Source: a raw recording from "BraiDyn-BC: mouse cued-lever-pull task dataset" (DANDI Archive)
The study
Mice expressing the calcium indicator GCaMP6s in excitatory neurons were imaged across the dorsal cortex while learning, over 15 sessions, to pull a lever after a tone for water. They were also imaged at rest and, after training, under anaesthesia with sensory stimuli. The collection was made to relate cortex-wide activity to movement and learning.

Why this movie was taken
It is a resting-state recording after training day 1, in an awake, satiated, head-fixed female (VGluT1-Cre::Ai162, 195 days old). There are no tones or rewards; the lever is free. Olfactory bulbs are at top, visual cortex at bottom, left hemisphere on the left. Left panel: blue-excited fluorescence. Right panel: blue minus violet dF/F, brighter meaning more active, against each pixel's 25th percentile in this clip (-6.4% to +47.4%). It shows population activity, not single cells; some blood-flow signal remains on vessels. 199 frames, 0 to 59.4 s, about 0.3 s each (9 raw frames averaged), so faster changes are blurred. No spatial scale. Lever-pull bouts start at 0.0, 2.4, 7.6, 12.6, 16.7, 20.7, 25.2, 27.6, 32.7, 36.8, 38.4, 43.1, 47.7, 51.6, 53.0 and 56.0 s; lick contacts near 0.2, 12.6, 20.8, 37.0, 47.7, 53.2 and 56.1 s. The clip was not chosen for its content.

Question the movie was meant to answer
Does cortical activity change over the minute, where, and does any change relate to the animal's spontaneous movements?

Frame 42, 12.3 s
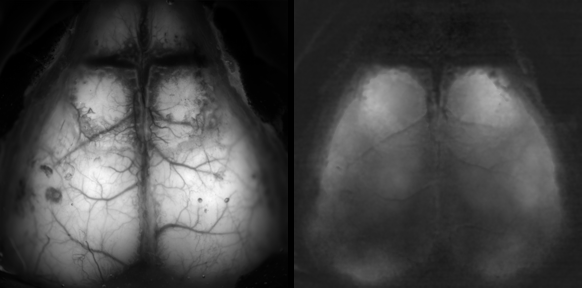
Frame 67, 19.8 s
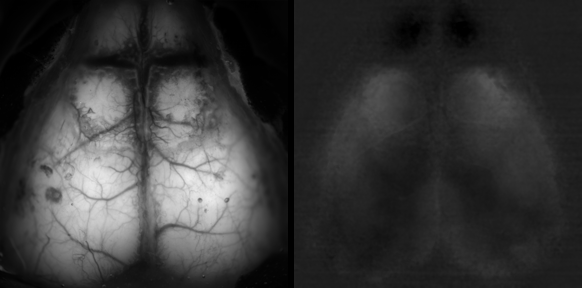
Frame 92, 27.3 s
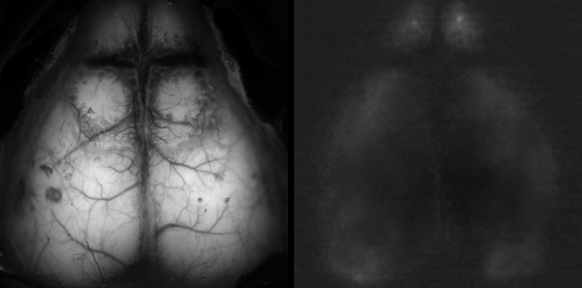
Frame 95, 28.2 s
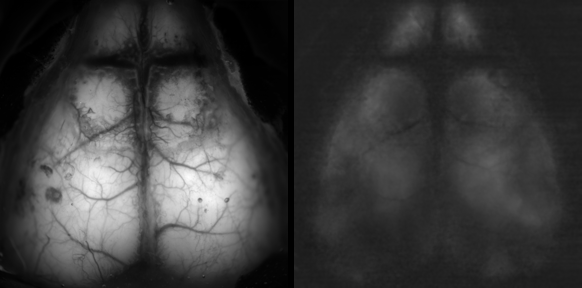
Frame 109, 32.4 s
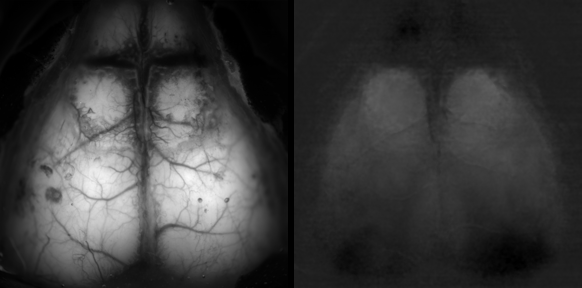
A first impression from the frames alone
Abrupt, stereotyped bilateral frontal-orofacial bursts, some with no lever bout or lick. Nine brief bursts rise within one 0.3 s step (for example 12.3, 25.2, 40.2, 43.2, 51.6, 57.9 s), fade within about 0.6 s and keep nearly the same two-hemisphere map. Those at 31.2, 40.2 and 57.9 s have no bout or lick starting. The fixed map could mean one repeated face or startle movement, an arousal transient, or abnormal synchrony. Interictal-like events strongest in anterolateral cortex are reported in some GCaMP6 transgenic lines (PMC5604087), but nothing in this movie shows that these bursts are such events. Timing with short pulls is compatible with motor commands too.

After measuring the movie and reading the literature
Large brief frontal flashes recur in one mouse
In one resting mouse, nine very large, half-second, two-sided flashes of activity crossed frontal and side cortex in a minute, six of them starting with a lever pull, and similar flashes returned in two later sessions away from recorded pulls; whether they are facial or body twitches or abnormal discharges was not tested and cannot be told from these data.

The tests that would decide the cause could not be run: no field potential, no face video, no 30 Hz frames were available. So the events are established and their nature is not.

In one resting mouse, frontal cortex on both sides flashes nine times in a minute, each time by 27-44% and for about half a second. The next largest frontal peak stands out by 17%. Anterolateral frontal and lateral cortex always take part; other areas join only sometimes (map correlation 0.62-0.98). Raw blue fluorescence shows the flashes, so subtraction did not make them. Averaging nine raw frames can only lower and widen a flash; it hides the true width. Clipping trims the largest. The excerpt is one minute of ten, so rates may not be typical.

Movement explains part. Six of nine flashes start with a pull (chance 2.2, p = 0.014), including four of the six shortest pulls; three do not. Yet ten of 16 bout starts bring little frontal signal and the most vigorous ten seconds bring no flash. In two later task sessions of the same mouse, none of 17 narrow frontal peaks falls at a pull start, and body load at flashes is not raised in any of three clips.

The pattern resembles epileptiform events in some GCaMP6 lines (PMC5604087). Several measurements oppose that. On day 8 the amplitudes form a continuum and none of 14 peaks stands out from that clip's own variability. On day 15 a rewarded pull gives an equally large event with the same map, only wider. Another mouse, #61, has brief posterior events up to 26%, so brevity and size are not peculiar to #125. Anaesthetised slow waves can share the map (all). Related Slc17a7 lines were rarely affected. I therefore put discharge at about 40%, an unrecorded face or body twitch at 37% and pull commands at 13%.

A tiny image shift at every flash looked like proof of a twitch, but it follows front-to-back brightness in six of six movies, even under anaesthesia, and decides nothing.

The dataset paper states that its animals showed no aberrant short, large activity; the supporting figure could not be seen, so this is an unresolved tension, not a contradiction. What is left as new is a possible example in one VGluT1-Cre::Ai162 mouse out of four examined, three clips out of six. The archive's 30 Hz data and face, eye and body video could settle most of it: plot width against prominence for all 25 mice and look for a jaw, whisker or body movement at each flash. Only a field potential would justify the word epileptiform.

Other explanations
1. Brief unrecorded orofacial, whisker or body twitch, about 37%. For: frontal plus lateral map; 6 of 9 at pulls, 4 of 6 short pulls carry a burst; spontaneous whisk-twitches without locomotion are known (PMC13326863). Against: load not raised (but 2 s means hide a twitch); main-clip licks near 0.2, 20.8, 37.0, 47.7, 53.2 and 56.1 s come with only about 10-16%. Untested: face video exists in the archive, not here.
2. Forelimb pull command, about 13%. For: p = 0.014 and the day-15 rewarded pull with the same map. Against: 3 of 9 without a bout start, 10 of 16 bout starts without a burst, 0 of 17 task peaks at pull starts. Pulls under the 1 mm threshold would be missed.
3. Global arousal transient, about 8%. Against: half-second duration, frontal focus, olfactory bulb not raised. Pupil not available.
4. Optical, motion or correction artefact, about 2%. Against: raw blue, tiny shifts, anatomical map.

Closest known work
Nearest, opened: PMC5604087, epileptiform events in GCaMP6 transgenic mice. Same: large, brief, bilateral, anterolateral, 0.1-0.5 Hz, judged by prominence v width. Different: mainly Emx1-Cre;Ai93 (GCaMP6f), Ai162 not in its incidence table, LFP recorded in some mice. Left as new: only a possible example in one VGluT1-Cre::Ai162 mouse, without LFP.
PMC5550430 (opened): drug-induced seizures and interictal events in visual cortex with LFP; induced, other area.
PMC13326863 (opened): whisking twitches with body movement; supports the movement rival; auditory cortex, two-photon.
PMC6086366 (Daigle 2018, introduces Ai162): not readable; the source cites it for such activity, so an Ai162 case may already be in print.
PMC13738511 (only a short text): nothing relevant.

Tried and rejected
Twitch evidence from image motion: a 0.07-0.2 px shift along one axis accompanies 9 of 9 bursts, and brightness alone did not create it in my registration. But the shift tracks front-to-back brightness in 6 of 6 movies, including the anaesthetised one (R2 0.71-0.84), and burst shifts are predicted from burst-free frames. Probably bias in the authors' motion correction (inferred); it supports neither side.
Map likeness as a marker: rejected, ordinary peaks and anaesthetised waves reach 0.86-0.89.
Clear high-amplitude cluster in every session: rejected, only the main clip.
Brief large events only in #125: rejected, #61 has posterior ones.
Violet-correction artefact: rejected. Olfactory-bulb trigger: no consistent change.

